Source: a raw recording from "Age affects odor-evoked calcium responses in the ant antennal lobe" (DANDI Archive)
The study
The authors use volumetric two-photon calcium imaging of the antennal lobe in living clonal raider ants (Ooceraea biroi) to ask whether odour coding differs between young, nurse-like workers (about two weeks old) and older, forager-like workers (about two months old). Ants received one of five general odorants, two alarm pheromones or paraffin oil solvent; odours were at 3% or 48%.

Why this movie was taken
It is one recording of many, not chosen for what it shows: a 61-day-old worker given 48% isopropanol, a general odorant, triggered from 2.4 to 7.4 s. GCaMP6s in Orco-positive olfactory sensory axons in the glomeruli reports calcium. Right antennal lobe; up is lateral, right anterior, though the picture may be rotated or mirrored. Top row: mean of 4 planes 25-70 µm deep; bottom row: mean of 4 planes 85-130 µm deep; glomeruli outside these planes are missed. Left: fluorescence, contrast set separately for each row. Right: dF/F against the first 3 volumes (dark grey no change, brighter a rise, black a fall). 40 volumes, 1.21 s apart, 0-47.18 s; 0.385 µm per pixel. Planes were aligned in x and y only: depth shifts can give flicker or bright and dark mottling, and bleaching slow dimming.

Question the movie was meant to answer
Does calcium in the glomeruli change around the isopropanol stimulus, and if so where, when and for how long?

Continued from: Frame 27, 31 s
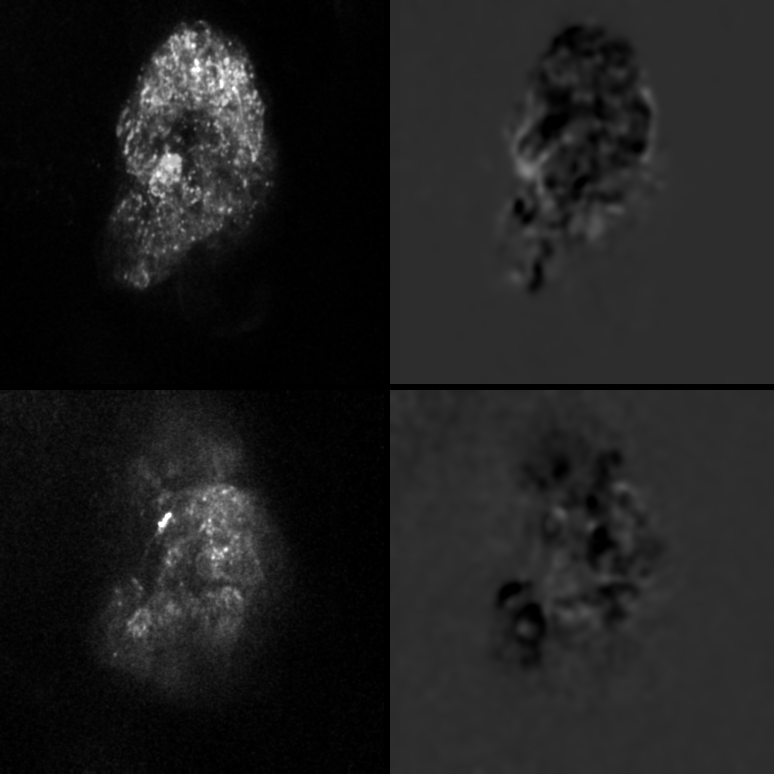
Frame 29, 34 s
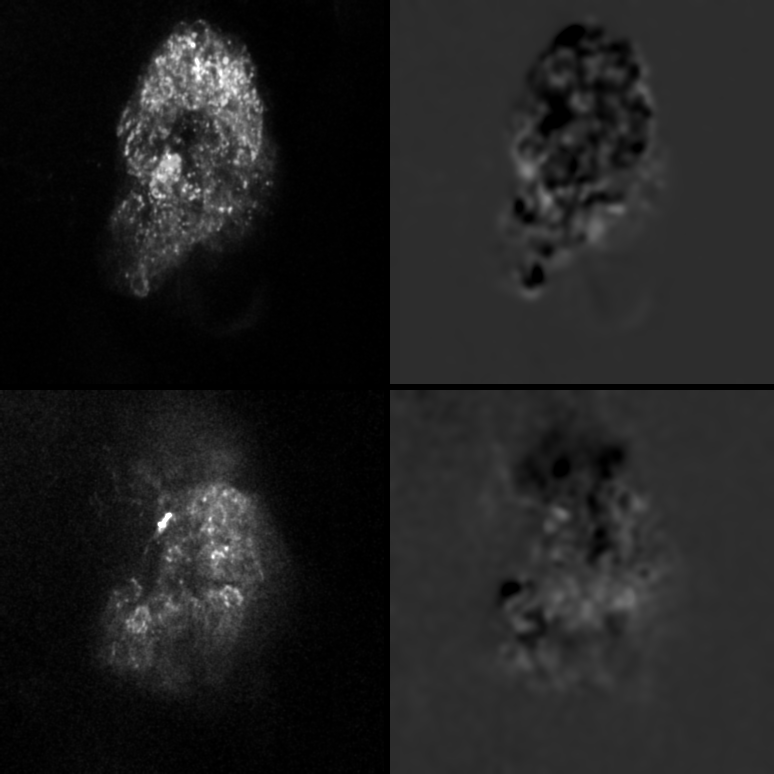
The deep antennal lobe shifts again by 33 s and the shallow lobe follows by 34 s, about 26 s after odour offset, so the new pattern is unlikely to be late isopropanol input. In the deep planes, a rise spans several medial and anteromedial glomeruli in one volume and persists at 34 s. It appears as an anteromedial ring-shaped glomerulus sharpens, the posteromedial dark crescents partly lift and the lateral dark patches spread. Such opposing changes across glomerular borders fit tissue moving through the planes better than calcium entry.

The shallow compact glomerulus is still round at 33 s, then loses its sharp outline at 34 s as the tip extends, the curved structure returns and dark mottling strengthens. The planes are probably scanned one after another, so a movement within one volume could reach the deep images first.

A faint ring reappears at the lateral candidate by 34 s, amid dark surroundings. Its return with displacement suggests that the residue noted at 25 s was largely misalignment, not slow calcium clearance.

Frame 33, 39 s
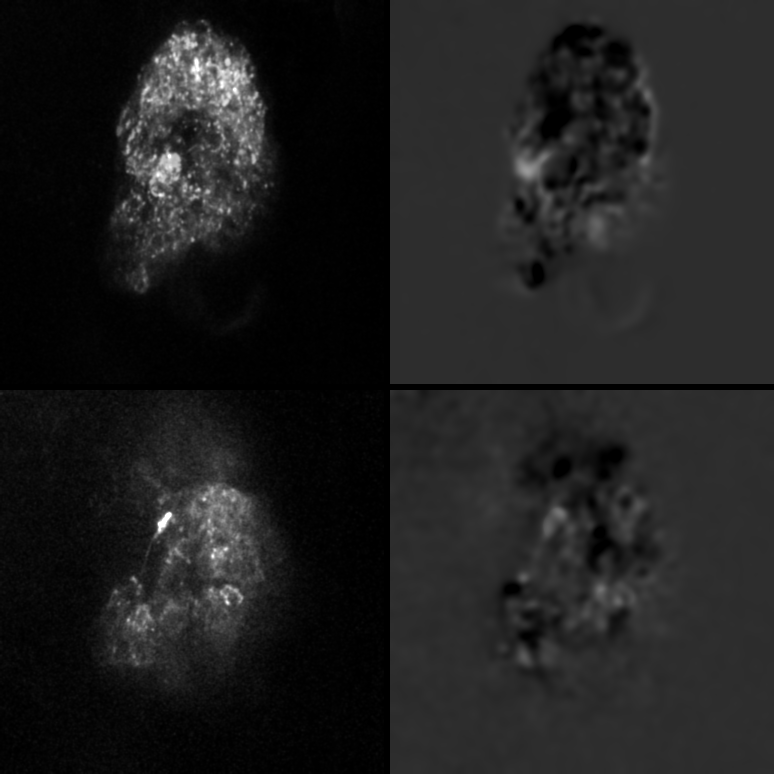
The deep sensory terminals lose most of the broad medial rise by 38 s, about 30 s after odour offset, but the lobe does not return to its starting depth. By 39 s a patchy rise re-forms around the anteromedial ring-shaped glomerulus, while posteromedial and lateral dark patches persist. A thin process, faintly and intermittently visible since about 19 s, fades at 35-36 s and is distinct again at 38-39 s. It runs from the compact, very bright deep structure toward the posteromedial glomeruli, with a matching narrow rise in dF/F. It could be an axon or fine bundle entering and leaving the planes, which supports changing depth more than renewed isopropanol input.

In the shallow lobe, the compact glomerulus becomes rounder again, while the small glomerulus on its posterior flank reaches its strongest rise, about 46%, at 39 s. That rise has now lasted some 20 s through many alignments, so a passing depth shift is an unlikely cause. Sustained or spontaneous activity of its axons is plausible, although local deformation beside the bright compact glomerulus cannot be ruled out.

The ring at the lateral candidate sinks back into darkened surroundings, giving no sign of a second response there. The widespread shallow darkening persists, consistent with lasting misalignment plus perhaps some bleaching.

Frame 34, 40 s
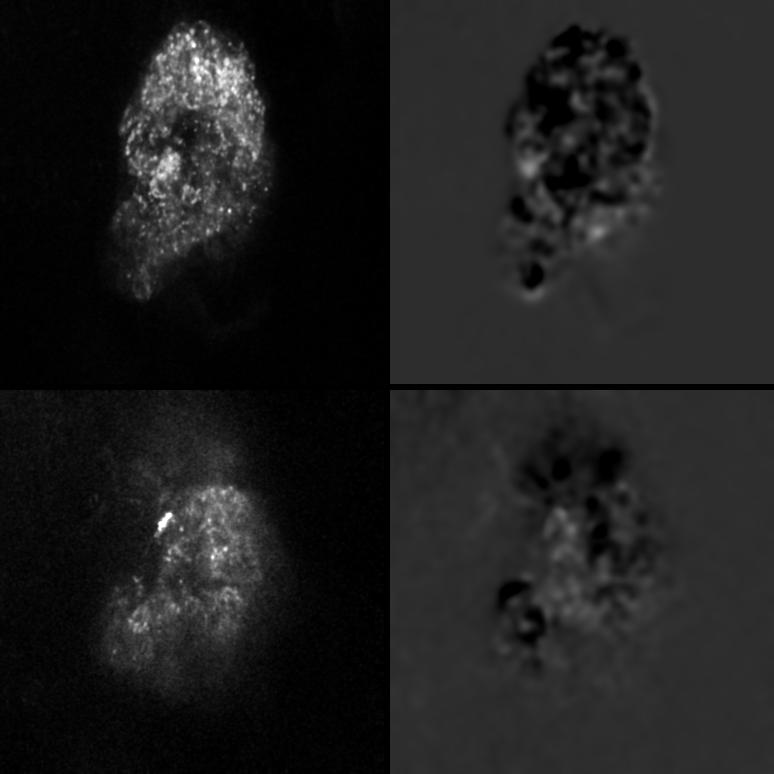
The antennal lobe shifts in depth again within one volume, about 33 s after odour offset, and its deep terminals show no sustained new response to isopropanol. In the deep planes, the thin process seen at 39 s almost disappears, and the anteromedial ring-shaped glomerulus blurs. This supports the process moving in and out of the planes. Meanwhile a diffuse rise spreads across the central and medial terminals, while the posteromedial glomeruli regain thick dark crescents. Calcium entry would not erase resting anatomy or produce such sharp-edged falls beside it.

In the shallow lobe, the compact glomerulus elongates and loses its clear border. The small glomerulus on its posterior flank dims from about 46% to 28% but stays clearly raised, so displacement changes how much of its signal is sampled without accounting for the whole rise. The tip extends, leaving a dark spot edged by a bright rim. The anteromedial rise strengthens slightly although the curved structure fades, so the link between them noted at 31 s is not consistent; late activity there remains unproven. The lateral candidate stays within darkened tissue, without a second response.

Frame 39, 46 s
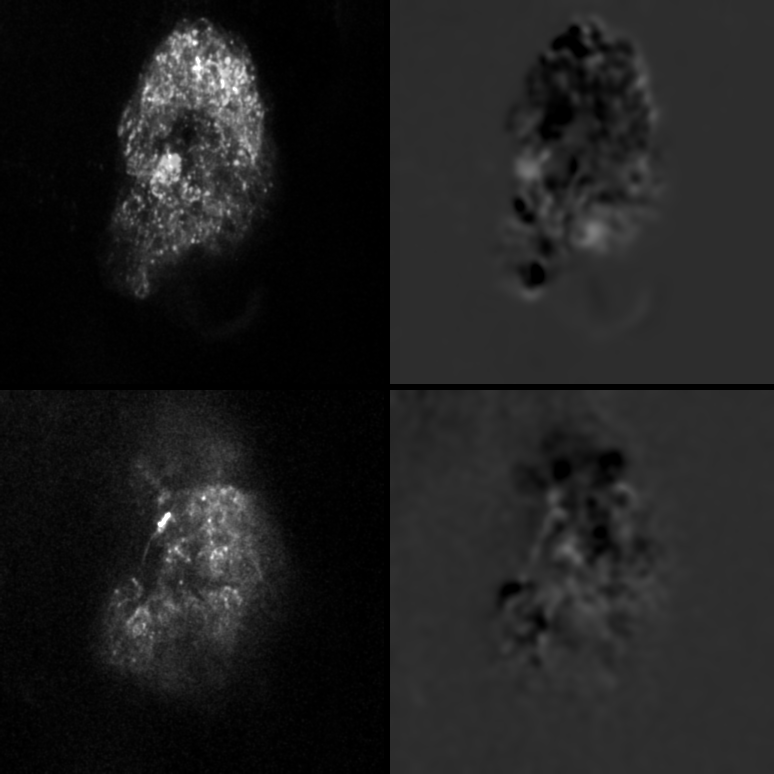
The lateral isopropanol candidate shows no second response by 46 s, about 39 s after odour offset, while the lobe keeps moving around a displaced position. In the deep planes, the thin process strengthens within one volume of its near loss at 40 s and stays visible, weakest at 42 s, keeping a narrow dF/F rise. It is probably a stable axon or fine bundle re-entering the planes. The diffuse central rise becomes patchier, and the posteromedial dark crescents partly lift.

The shallow darkening lessens at 41 s, deepens at 42 s and eases again by 46 s. Bleaching cannot reverse, so movement must explain much of it. The anteromedial rise is strongest at 42 s, when the shallow anatomy is farthest from its starting appearance, and weakest at 45 s, when it is closest. The curved structure follows only loosely, clearest at 41 and 46 s. This coupling to alignment weakens the case for late activity there.

The small glomerulus on the compact glomerulus's posterior flank stays raised at about 30-40% throughout, the one steady late signal. Since it appeared well after the odour, the earlier, fading rise of the lateral candidate remains the more convincing response to isopropanol.

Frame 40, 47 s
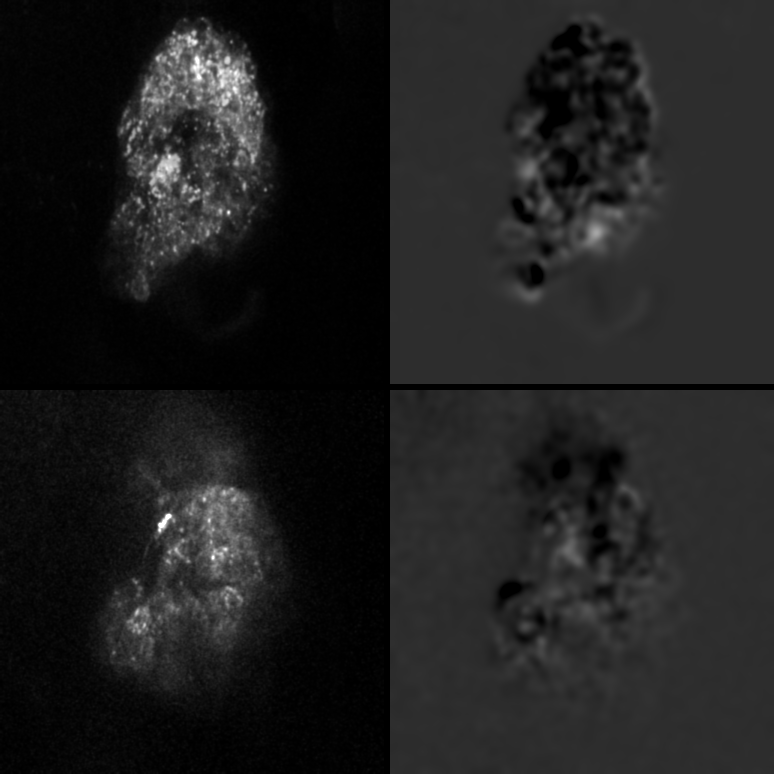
The antennal lobe ends the recording still displaced, about 40 s after odour offset, with no second response in the lateral isopropanol candidate. The shallow darkening deepens across the lateral and central glomeruli within one volume, too abruptly for bleaching, as the compact glomerulus elongates and a dark patch forms beside it. The anteromedial rise brightens and broadens markedly, again with the curved structure visible and the shallow anatomy far from its starting appearance, so late activity there remains unsupported. In the deep planes, the thin process weakens together with its narrow dF/F rise, as expected if it is leaving the planes. The small glomerulus on the compact glomerulus's posterior flank is still raised by about 26%, a late and sustained change of unknown cause.

The lateral candidate stays dark. Over the whole movie, its rise during the pulse, whole-glomerulus shape and gradual fade over roughly 10 s after offset make it the most probable isopropanol input, with weaker, broader input to the anterior deep terminals also likely. Movement prevents a firm decay time and could hide other responses, so this recording cannot show how many glomeruli isopropanol recruits.

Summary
Each olfactory sensory axon ends in one glomerulus, generally shared by neurons with the same receptor. When odour opens receptor-Orco channels, these neurons spike, calcium enters their terminals and GCaMP6s brightens, so the movie reports input to the antennal lobe. At rest (0 s) the terminals show almost no dF/F. From about 4-5 s, during isopropanol (2.4-7.4 s), mixed rises and falls appear as the brain shifts in depth. One lateral glomerulus in the shallow planes rises to about 19% at 5 s and 43-45% at 7-8 s, holds 38% at 11 s despite changing alignment, and falls to about 8% by 16 s and near zero by 21 s. That is probably receptor-driven calcium, prolonged by slow clearance, lingering odour or the indicator. The anterior deep terminals add a weaker, broader rise that is probably partly real. A small glomerulus beside the compact one brightens from 13 s, sharply at 17 s, and stays raised to the end. Other late deep and anteromedial rises come and go as the resting anatomy changes, which fits displaced tissue better than firing. The lobe ends at 47 s still displaced, with the lateral glomerulus dark.

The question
Partly answered. Calcium probably rises in one lateral glomerulus, perhaps with weaker neighbours, from between 4 and 5 s, peaks at 7-8 s and fades over roughly 10 s after offset. The 10 s frame matters most, because the compact glomerulus has regained its starting shape while the rise remains. Compared with late volumes in which the lobe lay at a similar depth, the lateral glomerulus is still about 40-60% brighter at 6-11 s. A rise beneath it in the deep planes may be the same glomerulus. The same comparison leaves about 10-30% in the anterior deep terminals at 5-11 s but almost nothing at the anteromedial margin at 7 s, so the first is probably a weak response and the second mainly motion. A second isopropanol trial in this ant shows a similar lateral rise of up to about 33% and a weak deep one, whereas 3-hexanone drives the deep glomeruli strongly without a comparable focal lateral rise. Onset and decay cannot be timed firmly, and the number of recruited glomeruli is unknown. One old worker without a solvent control says nothing about age.

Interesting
1. The brain begins shifting during the odour pulse and keeps moving long afterward. Another old worker given isopropanol shifts at the same time, but others barely do. The ant may be reacting to isopropanol or airflow, or muscle or gut may be moving spontaneously. I am confident of the movement, not its cause. Filming the body during odour, solvent and blank trials, with a calcium-independent reference fluorophore, would test this.

2. A patch about 8 µm across, on the posterior flank of the compact glomerulus, roughly doubles its raw fluorescence by about 18 s and holds it for nearly 30 s through many alignments. It may be late or spontaneous calcium in a small glomerulus, or locally deformed tissue. I am confident that it persists, not of its origin. Repeated blank trials with a reference fluorophore would separate these.

3. Several glomeruli look like rings, with brighter rims than centres (deep at 34 s). Sensory terminals may concentrate in the glomerular rim, as some honeybee sensory axons do (PMC4148592), leaving the core to other neurites. I am moderately sure of the rings, less of the explanation. Immunostaining sensory axons and synapses with dye-filled projection neurons would test it.

4. The compact glomerulus is very bright at rest yet shows no convincing isopropanol rise, even in depth-matched volumes. It may have denser axons, more indicator or higher basal calcium. Motion-corrected odour panels, including alarm pheromones, could separate these.

